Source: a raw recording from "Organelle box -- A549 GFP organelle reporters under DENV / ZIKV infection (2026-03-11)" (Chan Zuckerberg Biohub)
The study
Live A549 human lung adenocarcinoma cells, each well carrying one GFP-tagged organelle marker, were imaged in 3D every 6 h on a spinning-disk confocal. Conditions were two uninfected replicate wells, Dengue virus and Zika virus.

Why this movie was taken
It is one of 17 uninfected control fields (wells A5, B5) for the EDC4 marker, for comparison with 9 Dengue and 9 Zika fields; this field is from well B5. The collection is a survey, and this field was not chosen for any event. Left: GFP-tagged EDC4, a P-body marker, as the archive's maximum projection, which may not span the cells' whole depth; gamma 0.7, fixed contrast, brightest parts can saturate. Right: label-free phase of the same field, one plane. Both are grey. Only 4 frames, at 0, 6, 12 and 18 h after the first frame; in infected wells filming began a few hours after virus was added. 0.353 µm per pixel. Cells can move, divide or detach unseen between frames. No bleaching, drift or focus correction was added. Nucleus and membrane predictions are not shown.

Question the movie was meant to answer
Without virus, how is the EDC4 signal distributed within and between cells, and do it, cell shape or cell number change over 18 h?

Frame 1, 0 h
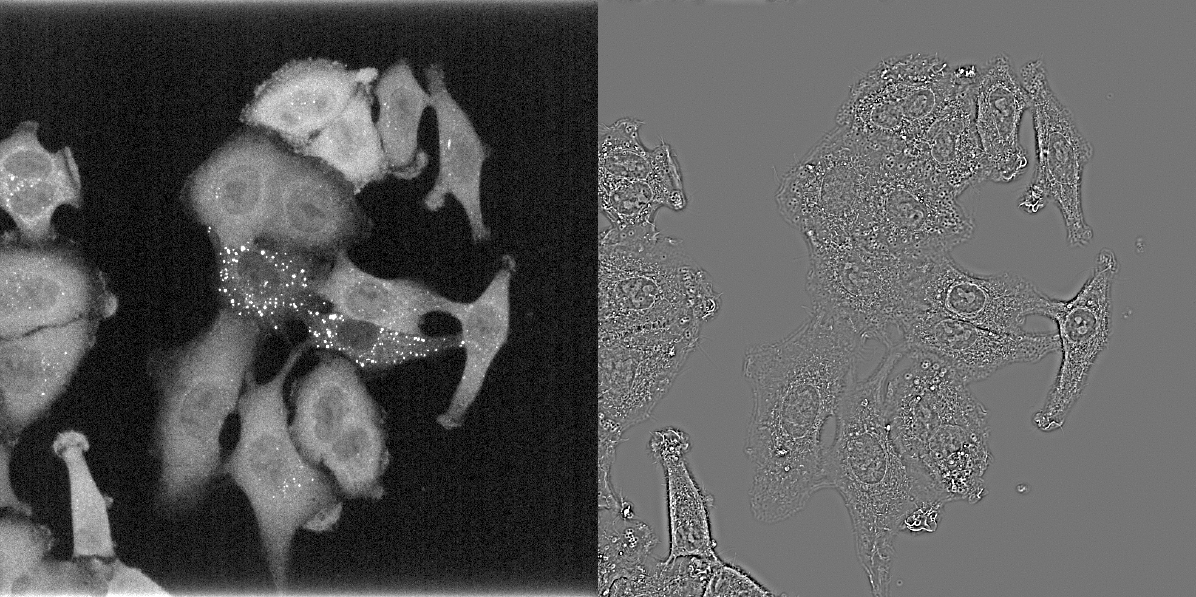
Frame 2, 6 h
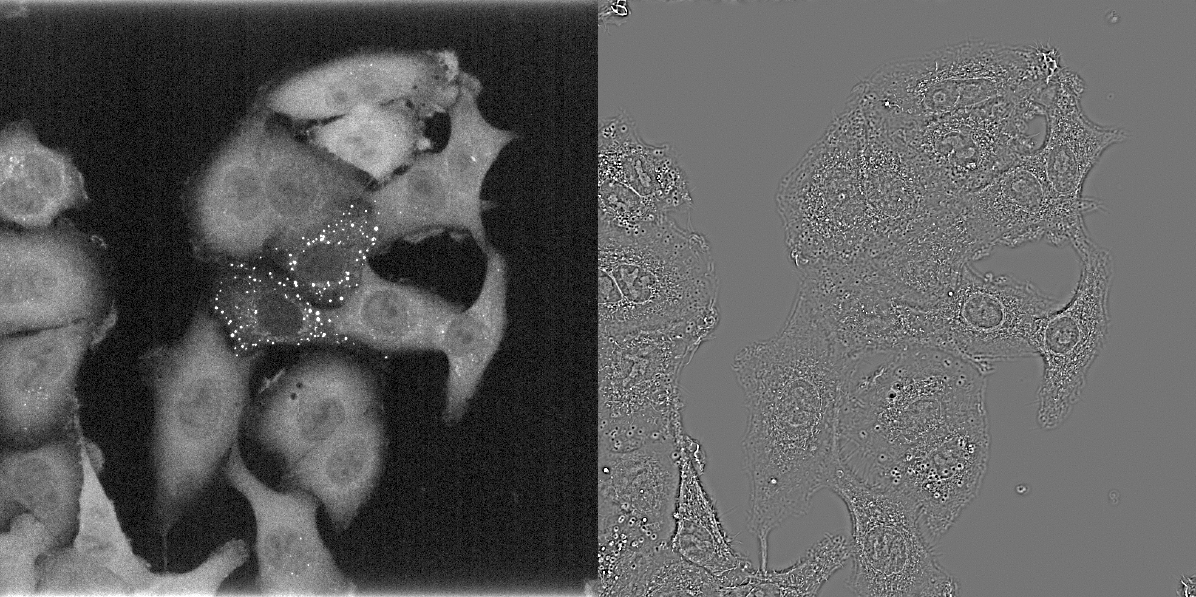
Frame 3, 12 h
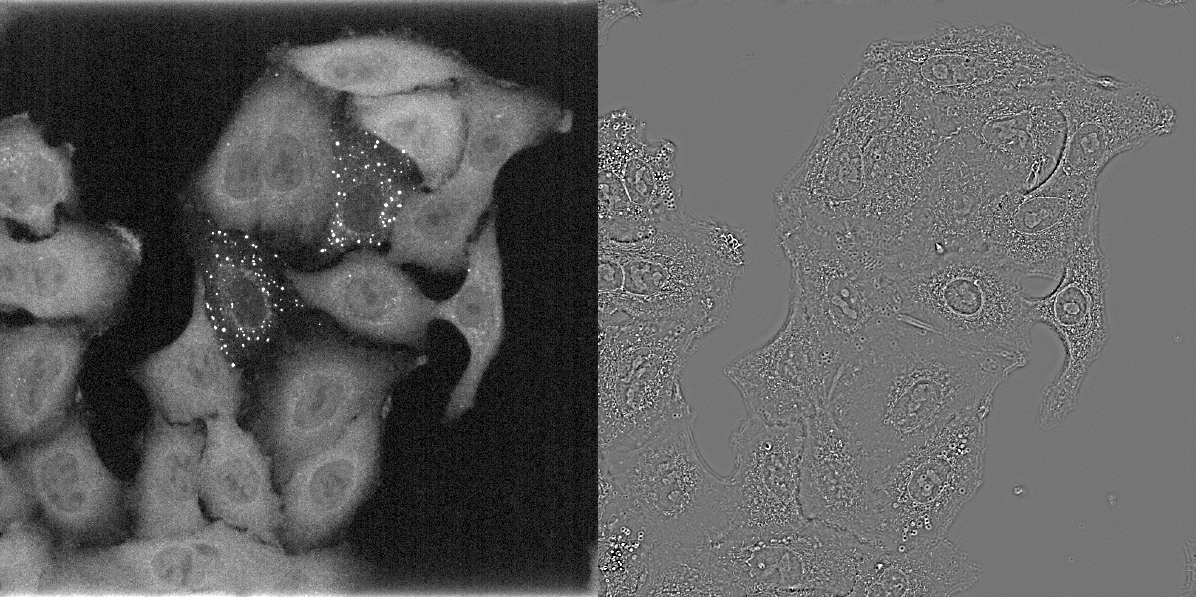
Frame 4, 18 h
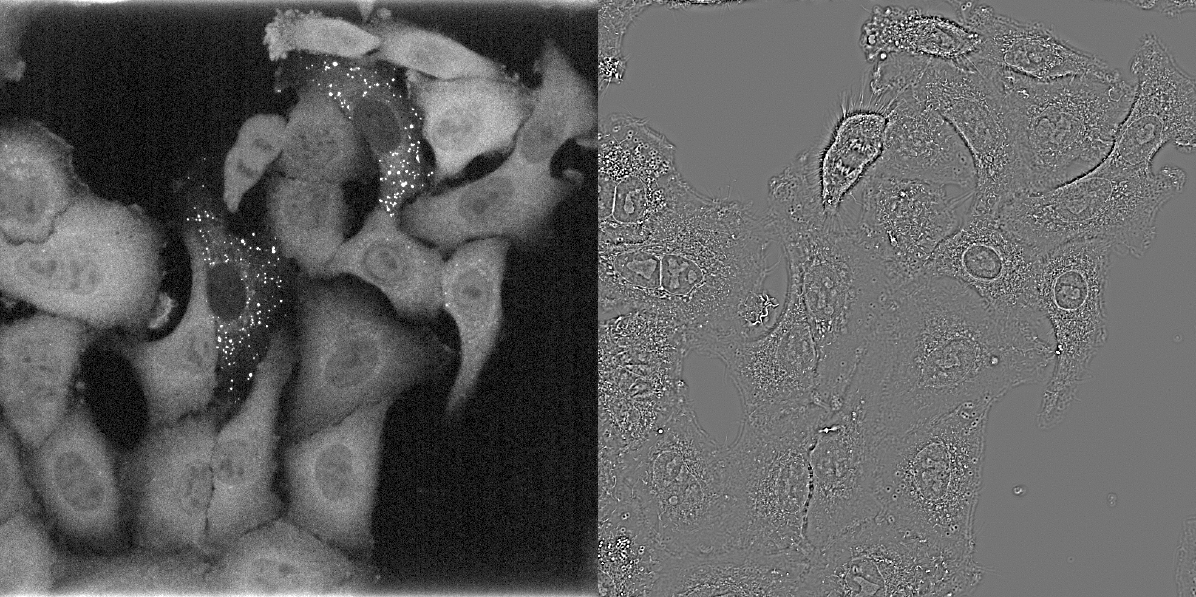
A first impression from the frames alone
EDC4-GFP shows two persistent, all-or-none cell phenotypes in one uninfected well. Seen: two cells hold dozens of bright granules, dim cytosol and dark nuclei at every time point. Their neighbours have filled nuclei and mostly diffuse signal. The difference survives separation of the pair, changes in shape and changes of neighbour, and no intermediate or converting cell is clear. Known: EDC4 is a large cytoplasmic P-body scaffold, so a filled nucleus is unexpected for a full-length fusion. Inference: the line is probably a mosaic of correctly tagged cells and cells expressing truncated, mis-integrated or unfused GFP. A heritable expression state is the alternative. If most cells do not report true EDC4, field-averaged comparisons with virus could mainly track the share of punctate cells in each field.

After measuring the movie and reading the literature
Rare granule-rich clusters in EDC4-GFP reporter line
In this P-body reporter line, 7 of 79 cells scored at the start showed many bright granules on a dim background while the rest glowed evenly, and the granule pattern appeared to survive three inferred cell divisions, so the line is probably a mixture of differently tagged cells.

What cannot be settled comes first. The movies contain no sequence, blot, second P-body marker or dense time-lapse, so why these cells differ is untested. The strict 'all-or-none, no intermediate' claim also fails: one Zika-field cell with a filled nucleus carries 17 real strong spots.

EDC4 is a scaffold of P-bodies, cytoplasmic granules of the mRNA-decay machinery. In this uninfected field, 2 cells show 34-43 strong granules each over a dim cytosol and nucleus in 4 of 4 frames, while neighbours are evenly bright. They separate and change neighbours without changing pattern. Across six movies 7 of 79 cells scored at 0 h are punctate, in 4 of 6 fields, one patch each. In 9 of 9 frames with both classes every punctate nucleus is dimmer than every scored diffuse one; the nucleus:cytoplasm ratio overlaps. Scoring was by hand and not blind.

Could the display or projection produce this? Fixed contrast, gamma and saturation act equally on touching cells. The maximum projection may miss cell depth and favours bright granules and thick cells, so nuclear haze, mean signal and the diffuse rise at rounding are uncertain; it would not put dozens of granules in two cells and follow them for 18 h. Four frames hide divisions and conversions, and the six movies are a small part of 35 fields.

The other movies suggest inheritance. In A5_5 two punctate cells become four by 6 h and stay punctate. In the Zika field a punctate cell is replaced by a rounded pair: spots 48 to 16 and summed contrast 18.7 to 4.4, against 50 to 51 spots in its non-dividing neighbour, then strong granules again. These make three inferred divisions, with the pattern kept in 3 of 3. Loss at mitosis is known P-body behaviour, and the same paper reports no memory of P-body number.

A mosaic line is the best reading, about 65% for a difference in the tagged product. Mis-integration occurs in knock-in pools, but this line's making is not recorded. Against 'most cells make unfused GFP', diffuse cells carry weak puncta at 0 h, fading by 18 h; this is above noise at 0 h in the main, B5_4, A5_3 and ZIKV_8 fields, but not in A5_5 or DENV_7. Different dose of one fusion also remains possible (about 15%).

The practical point stands for the six fields seen: 0 h strong-spot counts were 90-122 in four fields with a punctate patch and 30 and 21 in two without, so spots per field depend on patch capture. No virus comparison was made. This is an ordinary kind of reagent finding, useful to archive users.

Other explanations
1. Same full-length fusion at different dose or expression state (about 15%). For: nine-cell comparisons at 0 h show mostly higher mean signal in diffuse cells (main 0.30-0.57 against 0.26-0.29), and EDC4 has a functional bipartite NLS. Against: means overlap in A5_5 (diffuse 0.30, punctate 0.23 and 0.31), and dim diffuse cells are not punctate. Projected intensity is not total protein, so this test is weak.

2. Lineage differences in real P-body physiology (about 8%). For: persistence, one intermediate cell. Against: no mother-daughter memory of P-body number in GFP-Dcp1a U2OS cells, another cell line and marker.

3. Contaminating or separately made cells (about 3%): phase shows no obvious difference; untestable.

4. Cell cycle, stress, local environment (about 7%): clustering allows a local cue. Against: the main pair separated and gained new neighbours, and cells apparently divided and stayed punctate.

5. Virus response (under 1%): present in uninfected wells A5 and B5.

6. Optical or processing artefact (about 1%): see report.

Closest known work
Nearest, PMC3534667 (opened by passages): P-bodies dissolve at mitosis and re-form, with no memory of their number (GFP-Dcp1a, U2OS). Same: granule loss in the rounded pair and return. Different: here the overall class is kept in 3 of 3 inferred divisions. What is left as new is only the presence of this mixed pattern in this archive's EDC4 line.

PMC10226222 (opened by passages): mis-integrations among mNeonGreen-positive knock-in cells; makes a mosaic plausible. Different genes and cells, localisation there was as expected, and this line may not be a knock-in.

PMC9987799 (opened by passages): EDC4 domains, C-terminal part still forms dots, bipartite NLS. I found no passage on where an N-terminal fragment alone goes.

PMC11098740 (opened by passages): pooled intron tagging; passages read say nothing on EDC4.

PMC13586276, PMC7279887 (abstracts only): EDC4 as P-body component.

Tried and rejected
Nucleus:cytoplasm ratio as class marker: overlaps, dropped. High spot counts in diffuse cells: checked by eye on overlays; spill-over beside punctate cells in main frame 4 and ZIKV frame 3, real in one ZIKV frame 1 cell. The looser ZIKV mitosis measurement (18.7, 5.3, 16.4, 18.3) used a 45-pixel circle that can include neighbours; replaced by tight outlines with a non-dividing control. Mitotic or rounded diffuse cells as comparison: 0 strong spots in 3 of 3, uninformative on inheritance. Steady division in B5_4 (one nucleus scored at 0 h, two at 18 h): not counted, because the early image is unclear. Searches for an earlier mosaic EDC4 or P-body line found none, in titles and abstracts only.

